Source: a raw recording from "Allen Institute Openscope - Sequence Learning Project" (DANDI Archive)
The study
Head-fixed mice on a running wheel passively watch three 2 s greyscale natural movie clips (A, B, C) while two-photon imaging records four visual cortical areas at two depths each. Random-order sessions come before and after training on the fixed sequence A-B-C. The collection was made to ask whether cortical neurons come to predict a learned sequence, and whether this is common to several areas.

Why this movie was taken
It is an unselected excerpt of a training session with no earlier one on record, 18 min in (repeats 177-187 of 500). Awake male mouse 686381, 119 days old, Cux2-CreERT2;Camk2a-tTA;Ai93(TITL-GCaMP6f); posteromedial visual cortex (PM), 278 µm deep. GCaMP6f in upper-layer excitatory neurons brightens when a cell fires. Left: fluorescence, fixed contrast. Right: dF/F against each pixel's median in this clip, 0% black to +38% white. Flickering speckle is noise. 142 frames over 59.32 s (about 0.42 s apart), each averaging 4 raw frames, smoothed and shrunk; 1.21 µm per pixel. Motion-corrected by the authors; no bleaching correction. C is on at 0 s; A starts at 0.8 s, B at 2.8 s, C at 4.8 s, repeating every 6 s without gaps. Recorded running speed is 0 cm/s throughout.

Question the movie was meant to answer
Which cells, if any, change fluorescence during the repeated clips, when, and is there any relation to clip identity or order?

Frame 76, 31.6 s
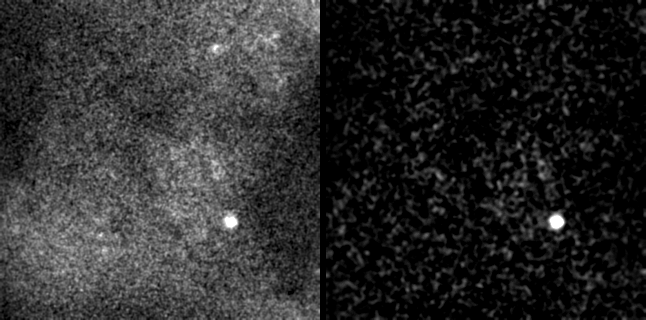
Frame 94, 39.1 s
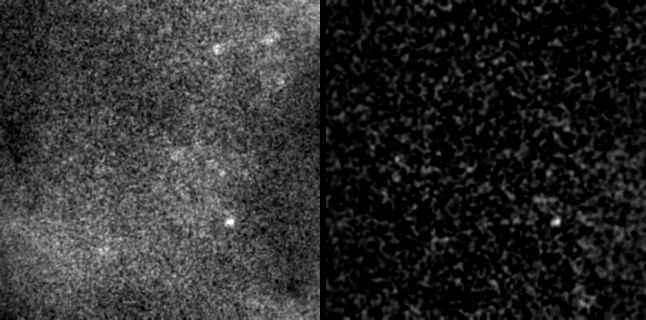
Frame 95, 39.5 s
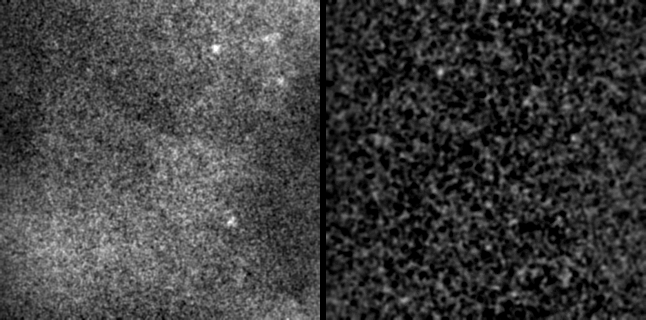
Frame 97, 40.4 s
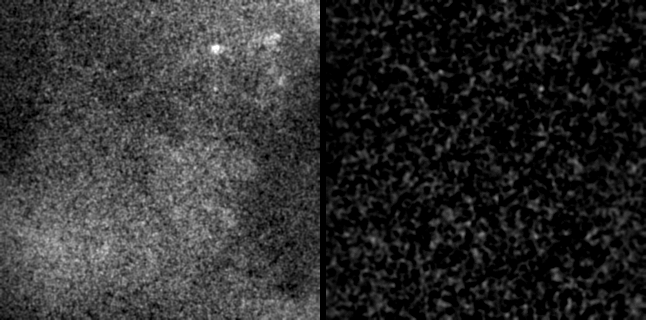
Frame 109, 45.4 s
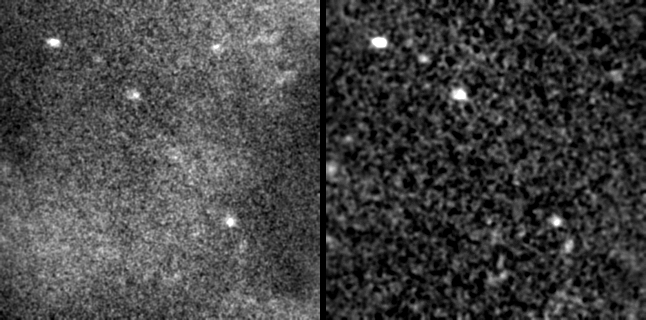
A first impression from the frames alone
Bouts start at scattered times but are strong about 1 s into clip A and collapse around A-to-B, only after 29 s. Seen: the soma is saturated or bright at 31.6-32.0, 37.9, 43.8 and 55.5-56.0 s, all about 0.7-1.2 s into A, in four of the last five A clips (silent at 49.6 s). Each bout then shrinks around early B. Onsets scatter over early C (29.0, 53.0 s), late C (42.5 s) and A. In the first five A clips the cell was in the plane and showed no strong A activity. My summary called it not clip-locked, judging mainly by onset, but peak and offset phase look more regular. Inference: a slow, state-dependent rise in excitability could let a weak A input through, with spontaneous or C-driven spikes added, or B could suppress the cell. GCaMP6f integration of any bout ending near A-to-B would give a similar picture, and display saturation hides the true peaks.

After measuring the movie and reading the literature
One neuron's five bursts mostly spare clip B
During one minute of a repeated three-clip movie, one visual-cortex neuron fired five irregular bursts, mostly during clips C and A, but five bursts are too few to show that the movie rather than chance set their timing.

The tests that could decide this, all 500 repeats at raw rate and a same-day shuffled order, cannot be run here; those that could be run disagree.

The neuron is real. In posteromedial cortex of a stationary mouse, one soma beside a dark vessel fires a bout at 17.25 s and four stronger ones after 29 s. The strong ones crest about 0.7-1.6 s into A in 4 of 10 A clips, all among the last five; 49.6 s is silent. Most soma pixels saturate at the crests, but a nearly unclipped halo shows the same four bouts, and drift is negligible.

The description needs narrowing. The cell was active before 29 s: the C bout, and a small bump at A+0.9 in the A clip just before the active epoch. 'Collapse around A-to-B' is too strong: light is clearly falling before B in 3 of 4 bouts and only marginally in the fourth, then decays over about a second as GCaMP6f would. Deconvolved activity lies mostly in C and A, with 0-13% in B.

Is that more than luck? With bouts set by hand, random shifts give B avoidance p of 0.0008-0.006, unaffected by leaked-light subtraction, though leaving out the last bout gives 0.023. But automatic bouts on an independently placed ROI give 0.09, or 0.26 if any clip may be the empty one; the fully unclipped halo gives 0.055 and 0.17. Shifting whole cycles gives mostly p above 0.05, although the test finds four injected A-locked transients 86% of the time. The cell was picked after looking, from 21 ROIs. The pattern is at best suggestive.

A shared change of state is not visible: 20 other ROIs are equally active before and after 29 s. A change private to this cell, and pupil, are untested.

Two later sessions of the same mouse register onto this field. In random order, a soma at the matching point fires near A+1.1 in 2 of 6 A clips but also in 2 of 9 B clips; in the other the position is silent. Identity is probable only (chance overlap 4.4%).

A by-product: background light follows the clips equally in dark and bright tissue, strongest 0.5-1 s into B. I infer stimulus-light leak. It cannot make this cell's crests, but warns against trusting B+0.4 'responses'.

Ten of 500 repeats, sampled every 0.42 s, could by excerpting alone produce the clip preference and the change at 29 s. The nearest work, on V1, already reports sparse movie episodes of unstable gain, and PM cells have several movie-fields. The record reports nothing on this cell. I judge it ordinary intermittent activity, with or without weak clip drive.

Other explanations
1. Chance phases of slow ongoing bouts, about 50%. For: scattered onsets (p=0.25), automatic-bout p=0.09/0.26, cycle tests. Against: hand-set bout test.
2. Weak, unreliable drive in C and A, about 45% (above).
3. Suppression by B, about 2%. Against: light clearly falling before B in 3 of 4 bouts; the probable same cell is active in 2 of 9 B clips on another day. Not excluded by the bout at 32.8 s.
4. Excitability rise after 29 s gating A, about 2%. A shared rise is not seen: 20 other ROIs active in 3.62% of ROI-frames before and 3.63% after; correlation 0.005; speed 0. A rise private to this cell is untested, and pupil is unavailable.
5. Learned A-B-C prediction, about 1%. No order comparison from this day.
6. Artefact, under 1% for the bouts. Clips leak stimulus light (inferred): additive background, dark-bright slope 1.12, r=0.93, brightest 0.5-1 s into B; in rec_16015088 slope 1.02 and flat in grey. It is low when this cell crests, and subtracting it does not change the result. Drift is negligible. Saturation hides crest shape but not bouts.

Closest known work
Nearest: PMC8397750 (passages read). Mouse V1 L2/3 neurons respond to repeated natural movies with sparse, time-precise episodes of unstable gain and high trial-to-trial variability. Same: episodic, unreliable activity to a repeated clip. Differs: V1, GCaMP6s, weeks, many trials, timing established statistically. What is left as new here: nothing beyond one more possible PM example, unproven.
PMC10619982 (passages read): about 97% of AM-PM units movie-tuned, about 6 movie-fields each, including immobile mice. Differs: electrophysiology, many repeats.
PMC4534383 (passages read): shared multiplicative gain and additive offset in V1. Differs: shared across the population; here other ROIs do not change together.
PMC8397766 (passages read): V1 movie responses drift across sessions. Differs: days, not a minute.
PMC10849505 (passages read): multi-day sequence learning in V1, activity at omitted stimuli. Differs: has omission and order tests, absent here.

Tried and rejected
Rayleigh on the reader's four peaks: circular. Average pre-29 s A response: z 2.1 only. Shared excitability rise: not seen. My earlier statement that all four bouts fall before B: narrowed to 3 of 4 clear after measuring noise. Automatic bout test over 21 ROIs: 7 had enough events; none gave any-clip p below 0.05, and this cell had the lowest (0.26). Cycle-locking positive controls: 44 of 59 ROIs in rec_16015470, 34 of 60 in rec_16015324, 3 of 13 in rec_16015072 at p<0.05, with possible light leak included. Seven of 21 ROIs in the main movie also pass; the six best have peaks in B, four at B+0.4 where leaked light is strong, so they are not accepted as tuning.
Processing: averaging 4 raw frames and 0.42 s sampling merges spikes and limits phase to about 0.4 s; display clipping hides crests; the right panel's clip-median baseline was not used for traces; excerpting ten of 500 repeats could by itself produce the apparent clip preference and the '29 s' change. Registration: mirroring rejected; shifts fit (whole-field r 0.69, 0.67; local r 0.68, 0.61 with the cell masked).

